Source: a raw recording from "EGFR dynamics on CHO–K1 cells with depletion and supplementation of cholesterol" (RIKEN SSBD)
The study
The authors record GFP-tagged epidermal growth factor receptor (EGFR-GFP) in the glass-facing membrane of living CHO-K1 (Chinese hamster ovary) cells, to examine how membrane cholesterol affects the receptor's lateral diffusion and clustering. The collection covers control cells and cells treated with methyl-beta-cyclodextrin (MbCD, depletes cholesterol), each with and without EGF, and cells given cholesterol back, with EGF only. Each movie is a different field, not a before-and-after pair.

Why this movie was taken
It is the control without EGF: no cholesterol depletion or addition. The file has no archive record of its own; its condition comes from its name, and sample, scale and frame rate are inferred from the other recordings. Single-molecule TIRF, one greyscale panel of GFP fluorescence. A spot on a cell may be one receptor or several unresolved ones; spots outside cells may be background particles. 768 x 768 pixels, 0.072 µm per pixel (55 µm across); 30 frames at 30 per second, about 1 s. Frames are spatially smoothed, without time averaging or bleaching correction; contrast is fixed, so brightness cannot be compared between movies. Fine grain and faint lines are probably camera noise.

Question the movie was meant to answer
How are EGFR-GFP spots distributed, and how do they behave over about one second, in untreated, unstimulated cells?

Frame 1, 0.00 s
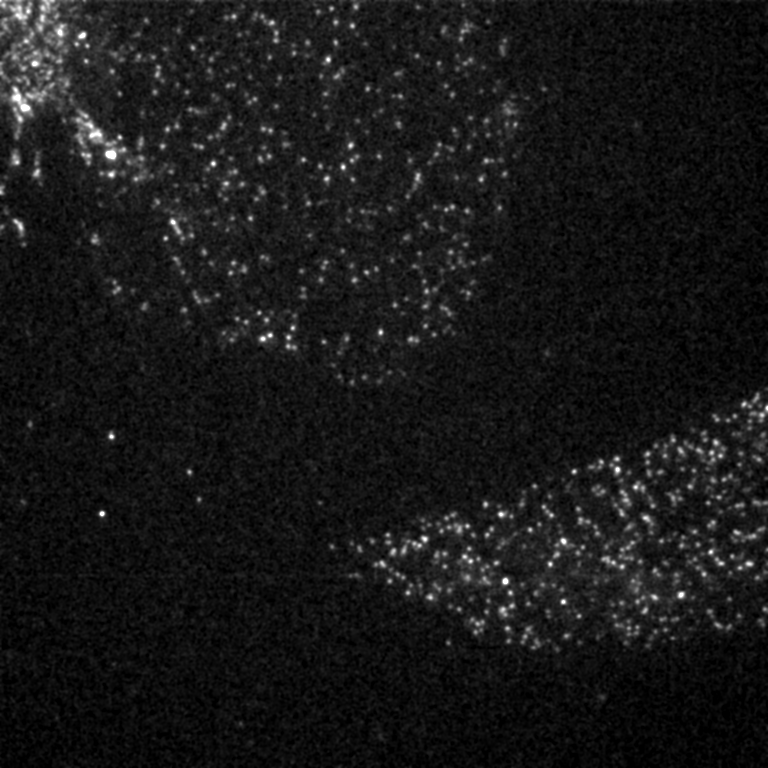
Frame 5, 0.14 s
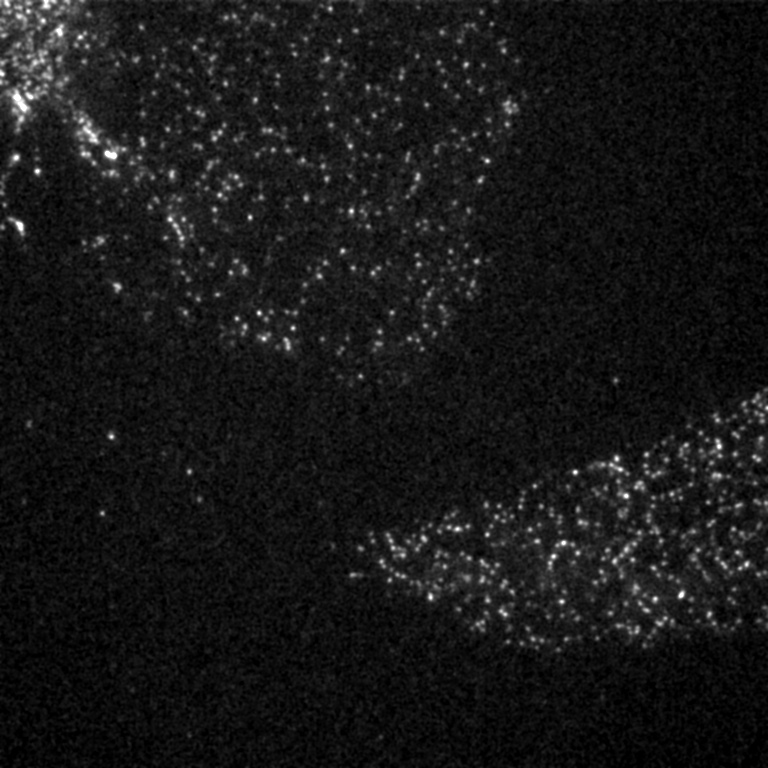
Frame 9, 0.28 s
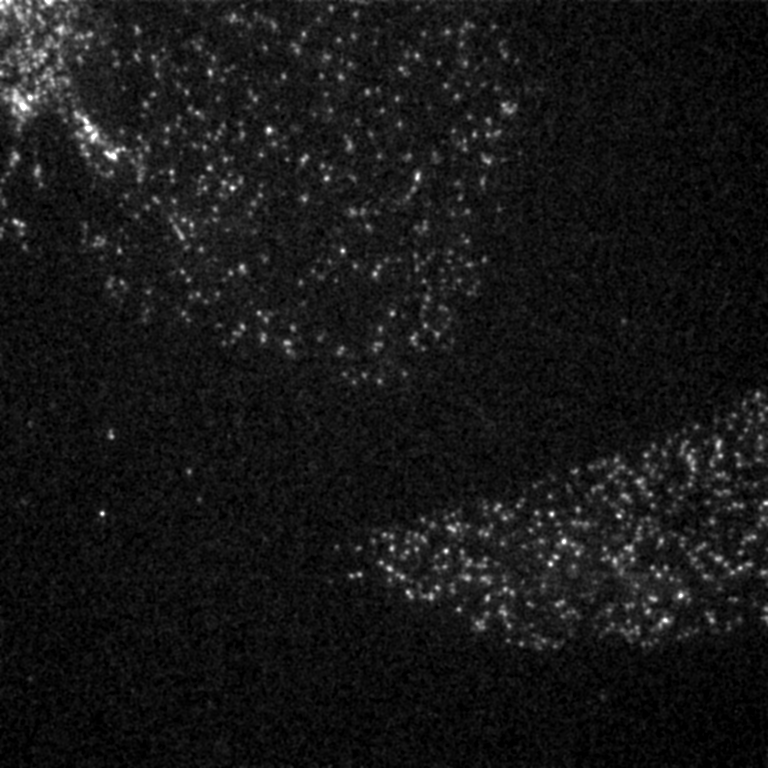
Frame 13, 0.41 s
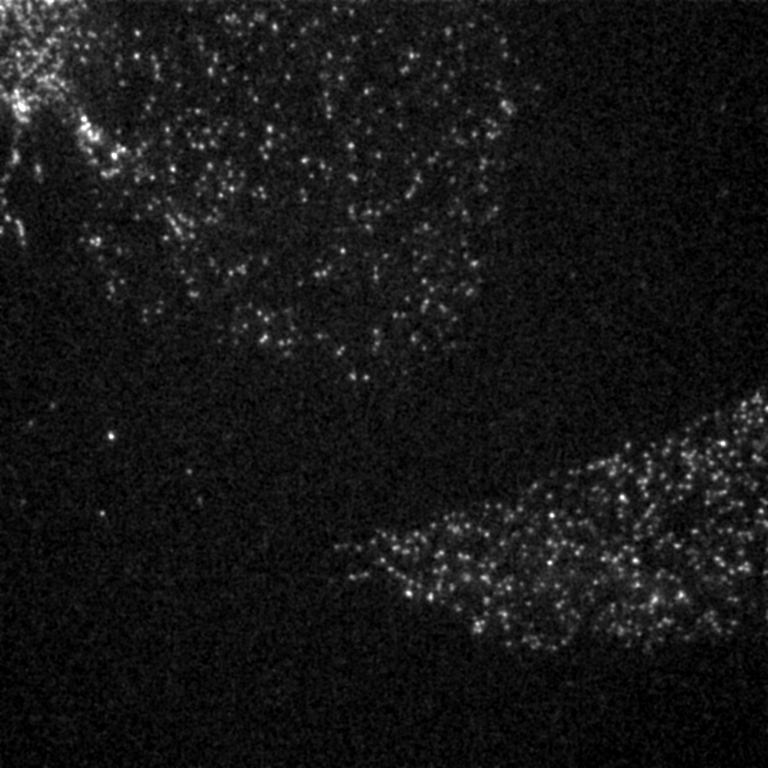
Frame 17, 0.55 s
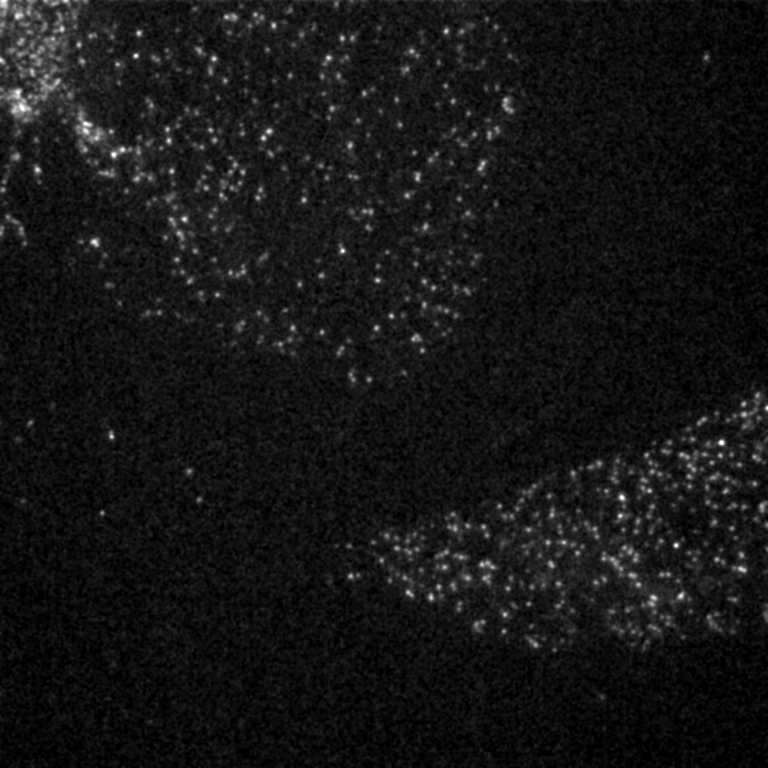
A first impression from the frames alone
Resting receptors keep to one long interior track that stands out more as the rest of the population thins. Seen: receptor spots occupy the row patchily from the start. From about 0.72 s to 0.97 s it reads as a beaded line, with further spots continuing it toward a margin site that holds a fixed spot for most of the movie. Detectable spots fall by about a quarter overall (notes), yet the row becomes easier to see. Inference: receptors on the track are exchanged less or retained longer than their neighbours, or newly arriving receptors are trapped there. An actin cable ending in an adhesion, a membrane ridge, or a neighbour's process lying under the cell could do this. Established: cortical actin can fence or tether membrane proteins. The background does not predict a track many micrometres long in unstimulated cells.

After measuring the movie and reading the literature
Slow receptor spots form a possible line
In one resting cell, unusually slow receptor spots form one curved line about 9 µm long that lasts the whole second; its shape alone could be chance, but slowness and motion along the line together make a hidden linear structure slightly more likely than not.

The tests that would settle this could not be run: there is no actin, adhesion or membrane-dye channel, no longer recording and no actin drug. What follows concerns one row in one cell of one movie.

A bent chain of EGFR-GFP spots about 9 µm long lies inside the broad cell. It is there in single frames and in early, middle and late averages, and holds mostly eight or nine spots where a random copy of its path holds two or three. Drift and repeated frames are excluded. The described continuation to the margin is not there.

The claim that it stands out more is weak. Spot number on the row stays flat while the cell loses about a fifth, but one comparable copy in eight does as well, and the searched path score falls slightly. Row tracks do not last longer than others, so neither retention nor trapping is shown.

Is it a structure or a lucky line? I compared it with the best 9 µm path in fields where the same tracks were scattered and rotated. By shape alone the row is ordinary: 16 to 28 percent of fields match it, and across the whole cell nothing is exceptional. The test is weak at this size: 12 planted tracks are found in 42 percent of runs, 16 in 92.

Behaviour says more. The 16 row tracks are slower than 61 nearby (MSD 3.2 against 8.2 px2), which 2 to 3 percent of chance paths equal. The path found from the second half of the movie alone is this row, and it predicts spots in the first half (p=0.036) and motion along itself (p=0.023). Other held-out results are not significant: along-row motion in the other direction (p=0.14) and slowness (p=0.24, 0.18). No scrambled field of 305 matches all three properties, combined p=0.013, chosen afterwards and for half the cell only. A straight rod elsewhere in this cell, with spots running along it, shows that linear confinement occurs here and that the measure sees it.

I put a real linear feature at about 52 percent and a chance chain of slow spots at 45. Averaging and the 1-s excerpt favour persistent spots and could help a chance chain look like a line. Actin, fold or neighbouring process is untested. None of four other movies has a path beating chance at p<0.05, nor does the row by shape. The nearest known work is actin-patterned GPI-GFP and PMT-GFP; slow unliganded EGFR is known. What would be new is one such line for resting EGFR. The source paper was not found.

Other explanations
1. Chance chain of slow receptors, picked because it persists (about 45%). FOR: shape p 0.16-0.28; whole-cell null; immobile spots make any chain persist, so the half-movie occupancy result is partly the slowness again; statistics chosen after seeing the row. AGAINST: the along-row motion and the combined p=0.013. 
2. Extra membrane near the glass (fold, or neighbour's process): one form of the favoured reading, not excluded. In 19 spot-free columns the profile has a shallow rise at the centre (31.6 against 26.7 at -7 px and 24.3 at +9 px), but a higher one off the row (35.2 at -17 px), and blur from neighbours could make it: undecided. 
3. Longer retention or fresh trapping (the reader's inference): not supported. 4 of 8 row tracks present from frames 1-2 last 20 frames or more against 58% of 284 elsewhere; median track length 13.5 frames on the row against 16 elsewhere; about 10%, n small. 
4. Drift, spliced or repeated frames: excluded. Averaging: could not create the row, since it is in single frames, but averaging and the 1-s excerpt favour any persistent spots and so could make a chance chain look like a line. Spatial smoothing (1.2 px) can join neighbours within a few pixels, not build 9 µm. 
5. Unresolved blinking pairs: could fake along-row motion of single spots; not tested separately.

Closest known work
Nearest: PMC13113970 (passages opened): GPI-anchored GFP and inner-leaflet PMT-GFP show fibre-like 'ghost' patterns mirroring cortical actin in TIRF, abolished by latrunculin and dependent on cholesterol, with diffusion unchanged. Same: linear membrane pattern in TIRF. Differs: other probes, many fibres, actin imaged, no slowing. Left as new, if the row is real: one such line for unliganded EGFR, with slower spots. 
PMC4648588 (passages opened): EGFR alternates between free, confined and immobile states, immobile ones in clathrin-coated pits, clustering without ligand. Explains slow spots one by one; no linear row in the passages read. 
PMC6076334 (passages opened): EGFR-GFP in CHO-K1 basal membrane has immobile, slow and fast states with or without EGF; no linear arrangement in the passages read. 
PMC5586345 (passages opened): MET mobility depends on actin and cholesterol; no row in the passages read. 
PMC10170156 (abstract only): unliganded EGFR confined in tetraspanin nanodomains. 
PMC5500227 (abstract only): actin fences imaged with membrane-protein tracks.

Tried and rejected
Rotated/shifted copies alone: very small p, rejected as proof because the path was picked by eye. Whole-cell search with density-weighted null: nothing exceptional; that null is conservative in dense areas, so repeated locally, where shape p is 0.16-0.28. Spike-in power: 92% for 16 added tracks, 100% for 20, but 42% for 12 and 8% for 8, so weak at this row's size. Cell-wide test that elongated tracks point at neighbours: this movie S=0.012-0.026, p=0.14-0.35, so no general alignment; three of four other movies significant only at 6-12 px, consistent with track swaps. Same-movie regions: lower-right cell best path p=0.07 with no along-path motion (p=0.94); left half p=0.08 through the rod. Survival: no excess. Source-paper searches: not found. An earlier draft called the spot-free profile flat; corrected under rivals.

